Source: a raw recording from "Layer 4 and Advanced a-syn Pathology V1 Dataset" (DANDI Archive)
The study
Alpha-synuclein preformed fibrils, which seed Lewy-like aggregates as in Parkinson's disease and Lewy body dementia, were injected into mouse primary visual cortex (V1). Neuronal calcium was imaged there in living mice, in layer 4 at 3-6 months and, in Thy1-jRGECO1a mice, at 11-13 months after injection.

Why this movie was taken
It is one of many recordings in the advanced-stage set, a spontaneous activity run from V1 of live Thy1-jRGECO1a mouse 1226, 13 months after injection. The file does not say whether this mouse got fibrils or was a control. Two-photon imaging shows jRGECO1a, a red calcium indicator in excitatory neurons that brightens when they fire; it does not label aggregates. Left: fluorescence, fixed contrast. Right: rise above each pixel's 30th percentile in this clip (dF/F), black 0% to white +23%; fine speckle is noise and embossed edges are tissue motion. Raw rate 10 Hz; four raw frames averaged per movie frame (0.4 s), then smoothed over neighbouring frames and in space, so brief events are blurred. Frames were rigidly aligned (largest shift 4 px). The clip is a 59.6 s excerpt (raw frames 1621-2220 of 3000), not chosen for its content. No stimulus is stated; scale not recorded.

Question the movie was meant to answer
What spontaneous calcium activity, if any, occurs in this field of V1, and where and when?

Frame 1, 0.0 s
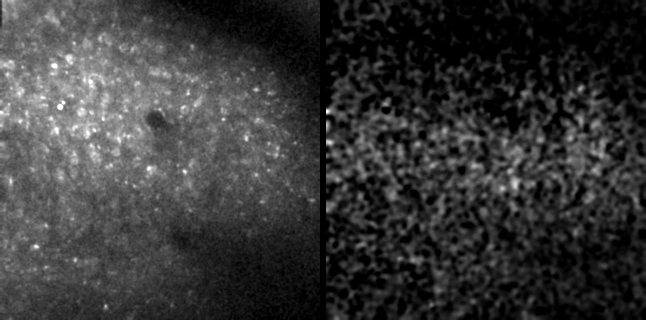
The tissue is primary visual cortex of a living mouse, where excitatory neurons expressing jRGECO1a lie within a dense mesh of dendrites and axons, the neuropil. When a neuron fires, calcium enters through voltage-gated channels, the indicator brightens, and pumps and buffers then clear the calcium over hundreds of milliseconds or more. With no stated stimulus, any activity would come from recurrent cortical and thalamic input and from the animal's arousal state. In other work, alpha-synuclein aggregates disturb synapses and firing, but this mouse's treatment is unknown and aggregates are unlabelled.

Small bright somata, some ring-like because the nucleus excludes indicator, crowd one side of the field, and a vessel probably makes the dark round gap among them. Very bright compact spots need not be active cells; jRGECO1a is known to accumulate in lysosomes.

The neuropil now sits modestly above its baseline in a broad band across the middle of the field, while no soma clearly stands out as firing. This could be shared, low-level population activity, but a slight change of focal plane could also lift a whole band, and the paired bright and dark edges at one bright cell betray tissue displacement. Whether the band fades and returns will help to separate these.

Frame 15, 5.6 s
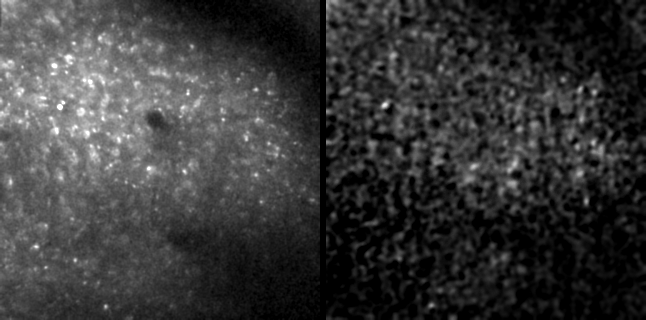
The neuropil eases slowly for almost five seconds, then begins to brighten. By 4.8 s the middle band has lost only about 2-3% of its fluorescence, without any wave of somatic firing. Waning shared input could do this, but so could slow drift or bleaching, because the loss is steady and smaller than a typical population event. Tissue toward the second dark region sinks by 1-2% over the same period. From 5.2 to 5.6 s the soma-rich tissue and the neuropil beyond the vessel gain about 3% together.

The fall on one side comes slightly before the rise on the other, so this is less a simultaneous switch than a decline followed by a new event. The brightest compact spot brightens beside a dark flank, which shows that the tissue is also moving. The mouse may have moved or become more aroused, which in other work raises V1 activity, so a real neuropil response and a shift of imaging depth could be mixed.

A few compact spots beyond the vessel stay raised through most of the interval. Without a clear onset and decay they are not convincing firing events.

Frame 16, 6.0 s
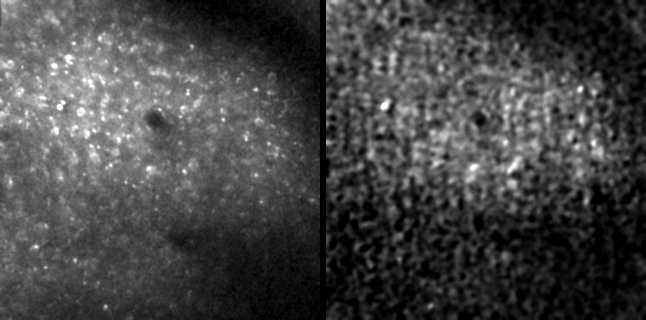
The neuropil around the vessel and beyond it rises together by about 4% within 0.4 s, and the middle band climbs above its level at the start. Tissue toward the second dark region gains only about 1%, so it takes little part. The rise is diffuse, filling the space between somata rather than picking out a set of cells, as expected if many dendrites and axons received shared input. jRGECO1a responds fast enough for this, and the smoothing would blur a sharper onset.

Motion remains a strong alternative. The vessel, which contains no indicator, stays dark and looks sharper, and the brightest compact spot intensifies, still beside a dark flank. A small depth shift through tilted tissue could also lift one band more than its neighbour.

The compact, partly elongated spots beyond the vessel brighten along with their surroundings, so they still do not establish independent somatic firing.

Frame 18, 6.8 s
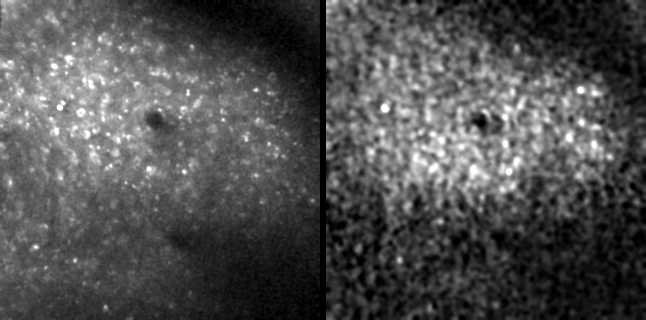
The neuropil around the vessel keeps rising for another 0.4 s and then levels off, and the elevation also covers more of the soma-rich tissue, both about 9-10% above their level just before 5.6 s. Tissue toward the second dark region has now joined weakly, up about 4%. A build-up over a second fits many dendrites and axons sharing synaptic input while calcium enters faster than it is cleared, although temporal smoothing stretches the apparent rise.

Lateral displacement seems to ease at the brightest compact spot, which becomes round and loses most of its dark flank. Sideways motion alone therefore explains the broad rise poorly. A depth change is harder to dismiss: compact spots throughout the active tissue gain contrast against their surroundings by roughly 20%, about twice the proportional gain of the neuropil. A purely diffuse calcium signal would leave that contrast unchanged. Clearer focus, or more light reaching the plane, would raise both, as would many somata brightening at once.

Some spots could be active somata, but they rise together and none shows clearly independent firing.

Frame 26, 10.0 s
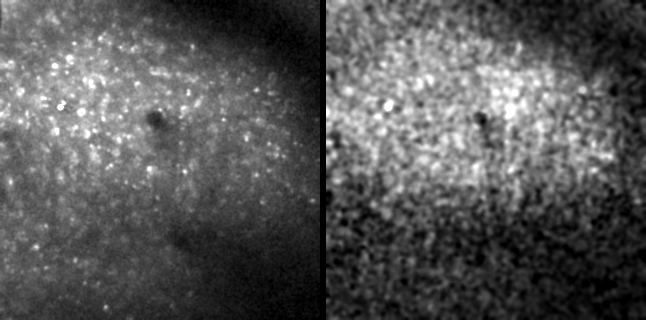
The neuropil elevation comes in two steps: it sags slightly at 7.2-7.6 s, then climbs higher and spreads through the soma-rich tissue, reaching about 14% above baseline by 10.0 s. The compact spots beyond the vessel, prominent at 6.8 s, lose most of their local contrast by 8.0 s. Sustained or renewed shared input, or raised arousal, could hold calcium up this long, since one brief burst should have decayed. Tissue toward the second dark region joins weakly, at about a third of the size.

A small patch of neuropil beside the vessel has led its surroundings since about 6.8 s and pulls further ahead by 9.6-10.0 s, when its compact core is about 24% up against 17% around it. This is the most local candidate for activity so far, perhaps a few neurons and their processes firing together, though no newly bright soma stands out in the fluorescence.

The brain is also still moving. The brightest compact spot stretches between 8.0 and 8.8 s, and the vessel's deficit fades then returns with a tail as the patch strengthens. A depth change could therefore have produced the patch; a decay there without another shift would favour calcium.

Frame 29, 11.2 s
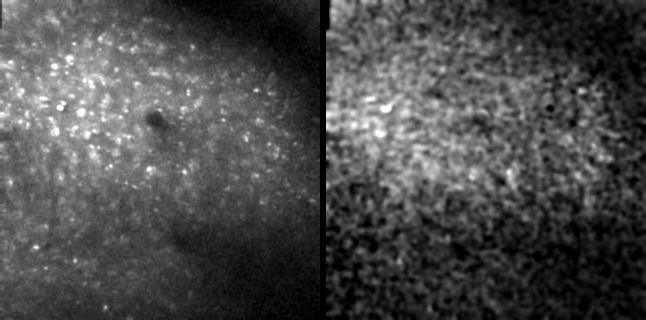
The neuropil around the vessel falls back toward baseline, ending an elevation of roughly five seconds. The local patch beside the vessel holds through 10.4 s, weakens sharply by 10.8 s and is no longer distinct at 11.2 s. Loss of shared input followed by calcium clearance could produce this, since jRGECO1a can decay over several hundred milliseconds. The vessel's relative deficit also fades, as expected if indicator-free lumen stays constant while the surrounding neuropil dims.

The decay is not the motion-free one that would have favoured calcium. By 10.8 s the brightest compact spot has become lopsided, and small points beyond the vessel have dropped below their baselines, probably because bright structures moved out of place or focus. The patch therefore remains an unproven response.

The soma-rich tissue farthest from the vessel stays raised, with two compact spots standing out. Both sit on structures already bright in the fluorescence, so displacement explains them at least as well as somatic firing.

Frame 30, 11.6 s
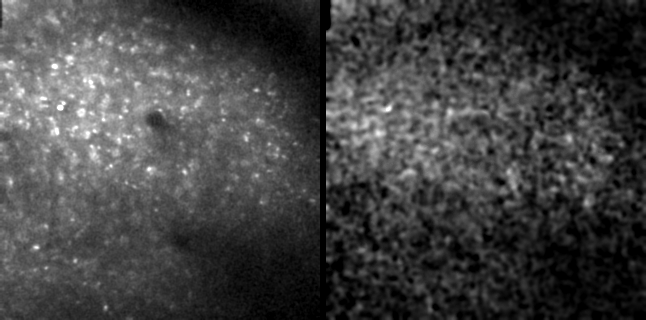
The soma-rich tissue, the part of the field still raised most, now loses about a quarter of its elevation within 0.4 s, dropping from roughly 12% to 9%, so the event that began near 6 s is ending there too. Somata and neuropil dim together, as expected if shared input had dropped and calcium were being pumped out and buffered. The tail of jRGECO1a decay and the smoothing both fit a fall this fast.

Some of the loss is probably tissue settling back. The two compact spots that stood out at 11.2 s dim and shrink, and the brighter one leaves only a small off-centre crescent on a structure whose fluorescence barely changes. A firing soma should instead fade across its whole body. Beyond the vessel, the point that had dropped below baseline recovers at the same moment, which supports the displacement reading in the last note.

A moderate elevation of about 5-9% remains around and beyond the vessel and through the soma-rich tissue, but no soma shows a distinct calcium transient.

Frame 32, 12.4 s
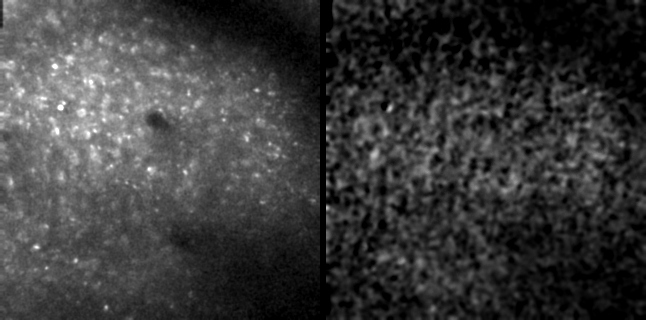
The soma-rich neuropil continues back toward baseline, with most of the fall over by 12.0 s and little further loss by 12.4 s, when it is still about 4% up. A fast drop followed by a plateau fits shared input ending and residual calcium being cleared. The remaining elevation is a low, even haze around and beyond the vessel.

Calcium clearance does not explain everything. Tissue at the margin of the soma-rich region drops below its baseline on the map, while tissue toward the second dark region, which had joined the elevation weakly, stops falling and lifts by about half a percent. The brightest compact spot regains paired dark and bright edges from 12.0 s. Opposite changes alongside that pairing indicate that the brain has shifted again, probably with some change of depth.

One small blob in the soma-rich tissue stands out at 12.0 s and stays put at 12.4 s as its surroundings dim. Its fluorescence is locally about 10% up, and it had been raised to a similar degree at 10.4 s, so it could be a weakly active soma or process. The shift coincides and the rise is only about three times the local noise, so it remains a candidate.

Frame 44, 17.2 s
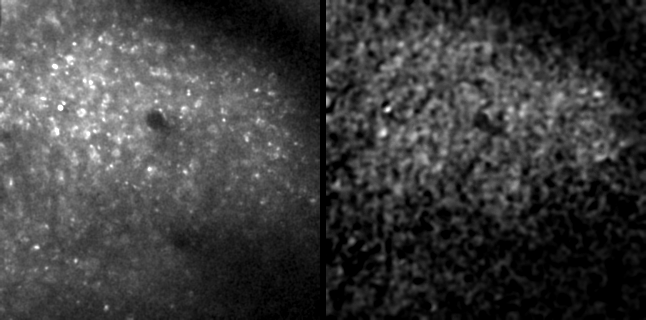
The neuropil first settles into a quiet state, then a second broad elevation builds. The low haze fades from 13.2 s, lingers beyond the vessel at 14.0 s and is nearly gone by 15.6 s, leaving little shared activity. The rise starts by 16.4 s, strongest beyond the vessel, and by 17.2 s fills the soma-rich tissue too, with gains of about 4-5%. Renewed shared input, perhaps with arousal, could drive calcium into many dendrites and axons over this second or so.

The tissue has probably changed depth as well. The brightest compact spot lacks clear paired edges during the quiet phase but regains them by 17.2 s. Compact spots across the field again gain contrast by more, in proportion, than the neuropil brightens, as sharper focus would make them do. Tissue toward the second dark region dips by under 1%, unlike its weak rise in the first elevation, so the two events do not share exactly the same footprint.

The candidate blob from 12.0 s has gone by 13.2 s. A different compact spot near the brightest one now stands out, but on an already bright structure, so somatic firing remains unproven.

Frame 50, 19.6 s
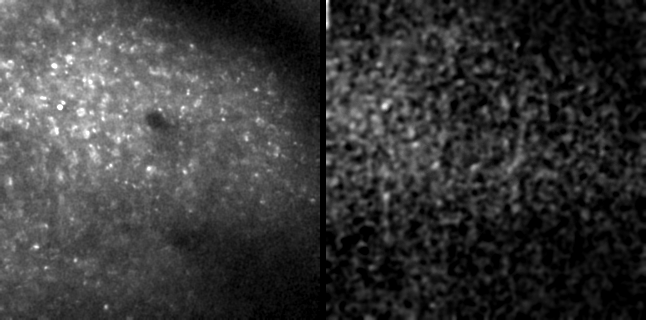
The second neuropil elevation peaks beyond the vessel at about 18.0-18.4 s, falls over the next 0.8 s and is nearly gone there by 19.6 s. It lasts about three seconds, shorter than the first. Shared input that builds and then stops, followed by calcium clearance, fits this diffuse rise and decay. The vessel's relative deficit is deepest at 18.4-18.8 s and lost by 19.2 s, as expected if unlabelled lumen stays constant while neuropil brightens and dims, although refocusing could do the same.

Depth change still competes: tissue toward the second dark region is lowest near the peak and recovers slightly as the rest falls. Different compact spots stand out beyond the vessel at different moments, without a clear somatic transient.

At 19.6 s a thin, curved line, faintly begun at 19.2 s, crosses the quiet neuropil beyond the vessel. It could be an active dendrite, but a capillary shadow shifting out of place is at least as likely. Only the soma-rich tissue keeps a weak elevation.

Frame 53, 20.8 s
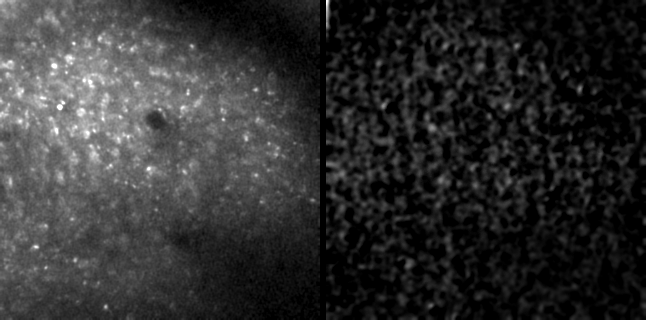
The soma-rich neuropil gives up the last of the second elevation. It is still raised at 20.0 s, clearly dimmer by 20.4 s and near baseline at 20.8 s, when little shared signal remains anywhere. Input that has stopped, with calcium being pumped out and buffered, fits this smooth fall of somata and neuropil together. As in the first elevation, tissue around and beyond the vessel fades first and the soma-rich tissue last. That order could reflect longer-lasting local activity, but tilted tissue returning through the focal plane could repeat it too.

The brain is still shifting: the brightest compact spot shrinks from a round blob to a crescent with a dark flank from 20.0 s, and the vessel becomes rounder and darker in the fluorescence even as its surroundings dim. The curved line fragments at 20.0 s and is gone by 20.4 s, which does not settle whether it was dendrite or capillary. One faint spot in the soma-rich tissue outlasts its surroundings, too weakly to call firing.

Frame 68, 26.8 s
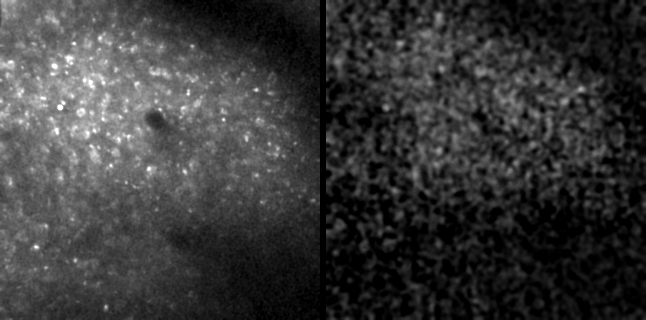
The neuropil stays quiet for about five seconds, then a third broad elevation appears between 25.6 and 26.8 s. Calcium remains near baseline through the lull, and the soma-rich tissue falls lowest around 24.0-25.6 s. The new rise then fills the neuropil around and beyond the vessel and through much of the soma-rich tissue without picking out individual somata. This fits synaptic input shared by many dendrites and axons.

The brightest compact spot shows only a faint signal without clear paired edges, so sideways displacement explains this rise poorly. Tissue toward the second dark region again does not join in, however, so a depth shift through tilted tissue remains possible.

The three rises begin roughly ten seconds apart. In other work, arousal fluctuates this slowly, and so does arteriolar diameter, which could move tissue or alter light absorption; three events cannot establish a rhythm. A brief bright patch at the vessel's rim at 24.0 s is gone by 24.8 s and is probably a shifting edge.

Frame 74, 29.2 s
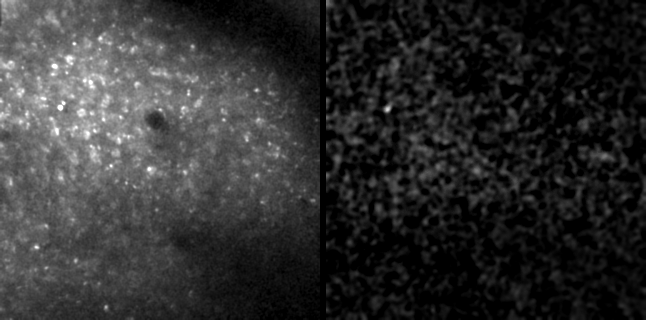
The third neuropil elevation peaks at about 5-7%, weakens unevenly and is nearly gone by 29.2 s, about as brief as the second. The soma-rich tissue peaks at 27.2 s and eases from 27.6 s, while neuropil beyond the vessel peaks at 27.6-28.0 s and then falls faster, leaving a weak patch on the soma-rich side, toward the second dark region, at 28.8 s. Shared input that stops, followed by calcium clearance, fits this diffuse fall. The vessel's relative deficit deepens near the peak and fades with the neuropil.

Tissue movement now accompanies this event as well, so the last note's argument against displacement is weakened. The brightest compact spot flares from 27.2 s, becomes elongated and outlasts the neuropil, while tissue beside it falls below baseline near the peak. A neuron firing there is possible, but a shifting bright structure is more likely. Several curved streaks cross the tissue beyond the vessel at 28.0 s and soon fade; their grouping suggests displaced edges rather than one active dendrite, and makes the similar line at 19.6 s less convincing as a dendrite.

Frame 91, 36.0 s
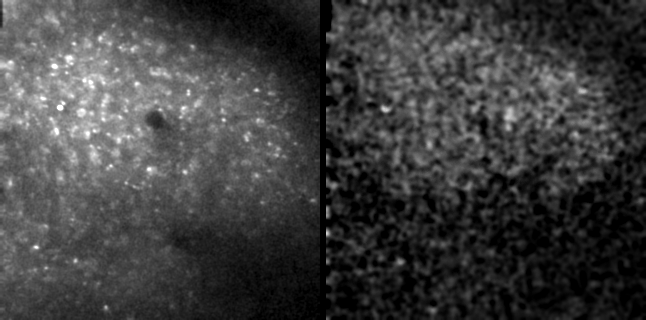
The neuropil stays quiet for about five seconds, then a fourth broad elevation appears between 34.8 and 36.0 s. Calcium signal is lowest in the soma-rich tissue and beyond the vessel around 32.8-33.6 s. By 36.0 s both regions have risen together by about 6-8%, with somata and the neuropil between them brightening diffusely, as expected from shared synaptic input. It follows the third rise by roughly nine or ten seconds, so the slow recurrence now looks more consistent, and slowly fluctuating arousal remains a plausible driver.

The brain has moved as well. At 36.0 s the image margin is blanked by a larger alignment shift, and the brightest compact spot becomes a crescent. Tissue toward the second dark region regains 2-3% by 34.4 s, before the main rise, and then adds less than 1% while the rest climbs. That early, separate change suits a depth shift, perhaps during movement that also accompanies arousal.

A compact patch beside the vessel, where the strongest patch of the first elevation lay, is about 17% up against 8% around it. It lies on already bright structures, so it is not convincing somatic firing, but its return in the same place is worth watching.

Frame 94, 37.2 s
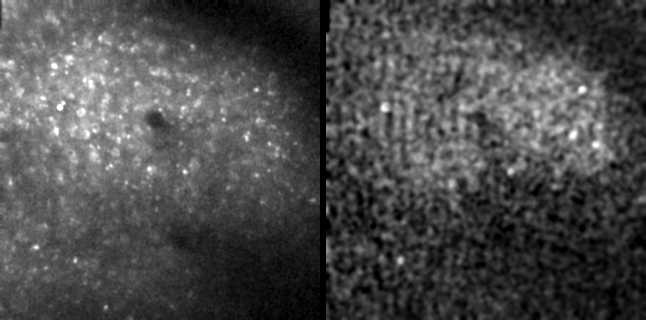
The fourth neuropil elevation keeps building for more than a second and becomes strongest beyond the vessel, at about 12%, while the soma-rich tissue gains only another 2%. Continued shared input, with calcium entering faster than it is cleared, fits this diffuse growth. A thin, dark curved line in the soma-rich tissue near the vessel, faint at 36.4 s, is clear by 36.8 s. It is probably an unlabelled capillary left dim as the neuropil around it brightens, or one brought into focus.

At 37.2 s tissue toward the second dark region jumps by about 3%, and several compact spots beyond the vessel become round and bright almost together. They could be coactive somata, but each matches a structure already bright in the fluorescence, and similar spots rounded up at 6.8 s. The brightest compact spot also turns from a crescent into a blob. A change this widespread and this sudden points to refocusing. The patch beside the vessel sags from about 17% to 13% from 36.8 s while its surroundings catch up, as a brief local response or a shifting structure would.

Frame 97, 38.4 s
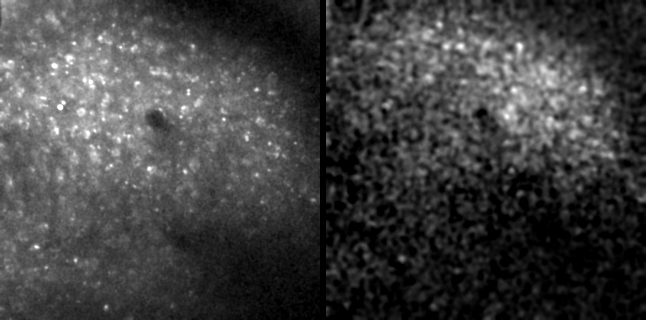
The fourth neuropil elevation holds through 37.6 s, then shrinks unevenly. Soma-rich tissue dims from about 9% to 6% by 38.4 s, so it is still clearly raised, while neuropil beyond the vessel stays near 10-11% and a small patch beside the vessel strengthens again to about 19%. Longer-lasting input there is possible, and the patch lies where one stood out in the first elevation. Because soma-rich tissue now declines ahead of tissue beyond the vessel, the earlier order, in which it faded last, is not a fixed property of the circuit.

Tissue movement probably contributes heavily. Tissue toward the second dark region, which had jumped to about 5% at 37.2-37.6 s, drops back by about 4%, the vessel looks sharper, and the brightest compact spot thins to a crescent and then nearly vanishes.

One isolated spot in the less soma-dense tissue peaks at 37.6 s, about 20% above its surroundings, and loses most of that by 38.4 s. This could be a neuron's calcium transient, but the spot is already bright in the fluorescence, had been raised since about 34.8 s and peaks alongside the compact spots beyond the vessel, so a shared refocusing is more likely.

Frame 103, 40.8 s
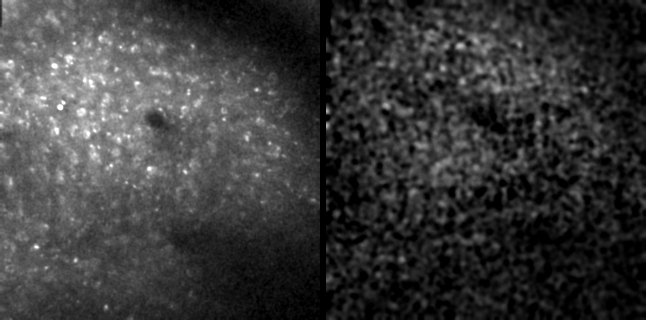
The fourth neuropil elevation ends, lasting five to six seconds like the first. Neuropil beyond the vessel stays high through 39.6 s, weakens from 40.0 s and falls fastest between 40.4 and 40.8 s. The soma-rich tissue holds a plateau of about 6-7% from 38.4 to 40.4 s, with only a slight further rise, and then dims too. Sustained shared input that then stops, followed by calcium clearance, fits the diffuse plateau and fall. The patch beside the vessel peaks at about 20% at 38.8 s and eases to 15% by 40.0 s, still above its surroundings, before it collapses with them, so it follows the broad event rather than ending on its own.

Tissue movement still competes. The brightest compact spot flares again at 39.6-40.0 s and shrinks by 40.4 s, and several spots beyond the vessel sharpen and fade with it. At 40.8 s the vessel's deficit becomes broader and ragged as tissue beside it drops below baseline, whereas indicator clearance alone should have weakened it. Tissue toward the second dark region changes by only 1-2% throughout. No soma shows a distinct transient.

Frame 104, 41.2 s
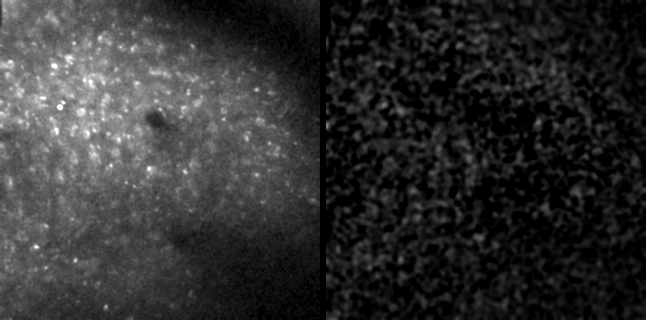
The fourth neuropil elevation nearly finishes collapsing, and the field comes within 1-3% of baseline in 0.4 s. Soma-rich tissue, the neuropil beyond the vessel and the dark margin each lose about 3% together; the region between the vessel and the margin was the brightest left at 40.8 s. Somata and neuropil dim together there, as expected once shared input has stopped and pumps and buffers clear the remaining calcium. Only a faint haze persists on the other side of the vessel.

The vessel's ragged deficit is now lost among tissue equally near or below baseline. Bright structures and the vessel's outline barely change in the fluorescence, so a large sideways jump is unlikely to explain this last fall. A small depth change is still possible, since tissue toward the second dark region falls by less than 1% and the field becomes nearly even.

The brightest compact spot and one beyond the vessel remain faintly raised, but neither shows a somatic transient.

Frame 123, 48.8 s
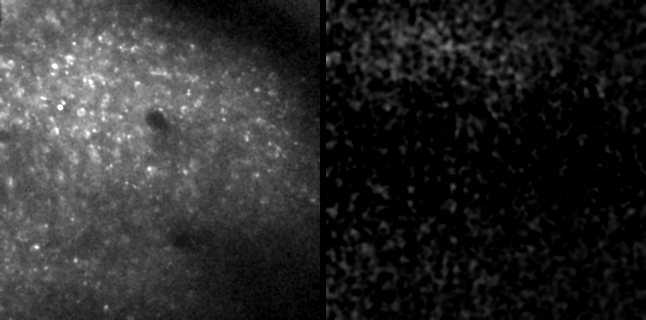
The tissue falls quiet by 41.6-42.0 s, then a fifth, smaller rise begins at about 42.4 s. Neuropil along the field's dark margin and beyond the vessel gains about 4% by 43.2 s, and the soma-rich tissue regains about 2% from its trough, while the band nearer the second dark region sinks by 1-2%. The onset follows the fourth by seven to eight seconds. The footprint overlaps the earlier events but is narrower, and the soma-rich tissue drops back by 44.0 s.

Compact spots gain contrast by nearly 10% while the neuropil around them hardly changes, and one side sinks as the other rises, so a tilted depth shift explains this better than shared firing. If a vessel shades the dark margin, its narrowing could also let more light through there, though no change in its width is evident. Local synaptic input remains possible.

The strip persists through 44.8 s, fades and retreats along the margin by 46.4-47.6 s, then strengthens weakly again at 48.8 s. The brightest compact spot shows a small off-centre glint at 46.4-47.6 s, probably displacement; no soma shows a convincing transient.

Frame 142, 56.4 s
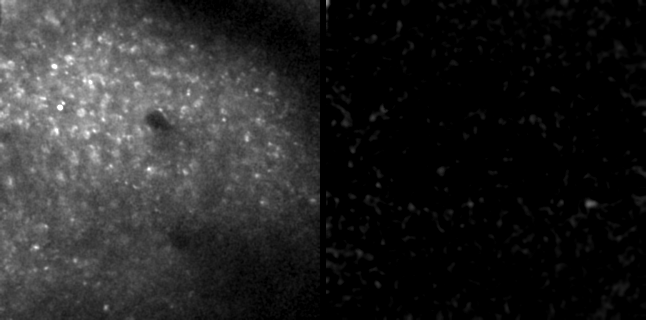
A single neuron probably fires while the surrounding tissue sinks into its dimmest state so far. Beyond the vessel, toward the second dark region, a soma-sized body brightens at 55.6 s, peaks at 56.0 s about 18% above its surroundings and is already fading at 56.4 s. The whole body around a compact spot brightens, with no dark counterpart beside it and no similar change in neighbouring spots, as a somatic calcium transient would look and as simple displacement would not. The event lasts about a second, which suits jRGECO1a after smoothing. Its decay remains to be seen, and one event cannot fully exclude a momentary change of focus.

The raised neuropil along the dark margin holds through 50.0 s, thins by 51.2 s and is mostly gone by 52.8 s. A weak haze toward the second dark region fades over the same period. The quiet level of the tissue has been slipping through the clip, by about 4-7% since the start, so bleaching or slow drift may account for much of the dimness, rather than neurons falling silent.

No broad rise follows, although the earlier spacing would put one near 53-55 s, so the idea of a regular recurrence weakens.

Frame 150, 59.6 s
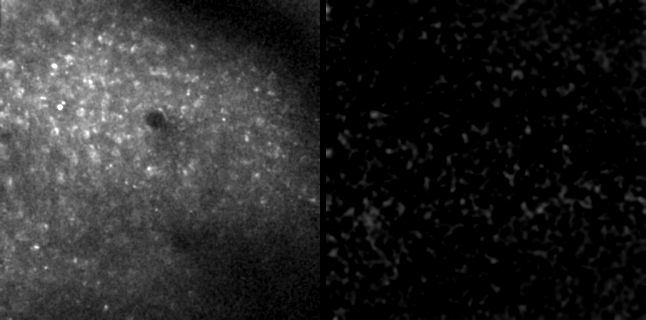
The single active body fades by 56.8 s, completing a rise and fall of about a second. jRGECO1a in Thy1 mice loses half its signal in roughly 0.1-0.2 s (PMC6181368), so a fall this quick is what a brief burst in one neuron should give once smoothed. It is the best somatic calcium transient in the clip, though a single event. A small ring-like glint at 58.0 s is weaker and does not rise clearly above noise.

The neuropil ends the clip near or below its baseline, with no broad rise. Shared input apparently stayed weak or absent, but the level also reflects the slow dimming across the clip, and falls below baseline show only as black. Faint speckle thickens at 57.6-58.0 s, mainly in the less soma-dense tissue below the soma-rich region, thins by 59.2 s and thickens again at 59.6 s; this is no larger than the flicker between frames, so small tissue movement or noise explains it as well as weak input would.

The population candidates are the four diffuse elevations, starting near 5.5, 16, 26 and 35 s, and a smaller one near 42.5 s. Compact spots sharpened with each of them, so none can be credited to firing alone.

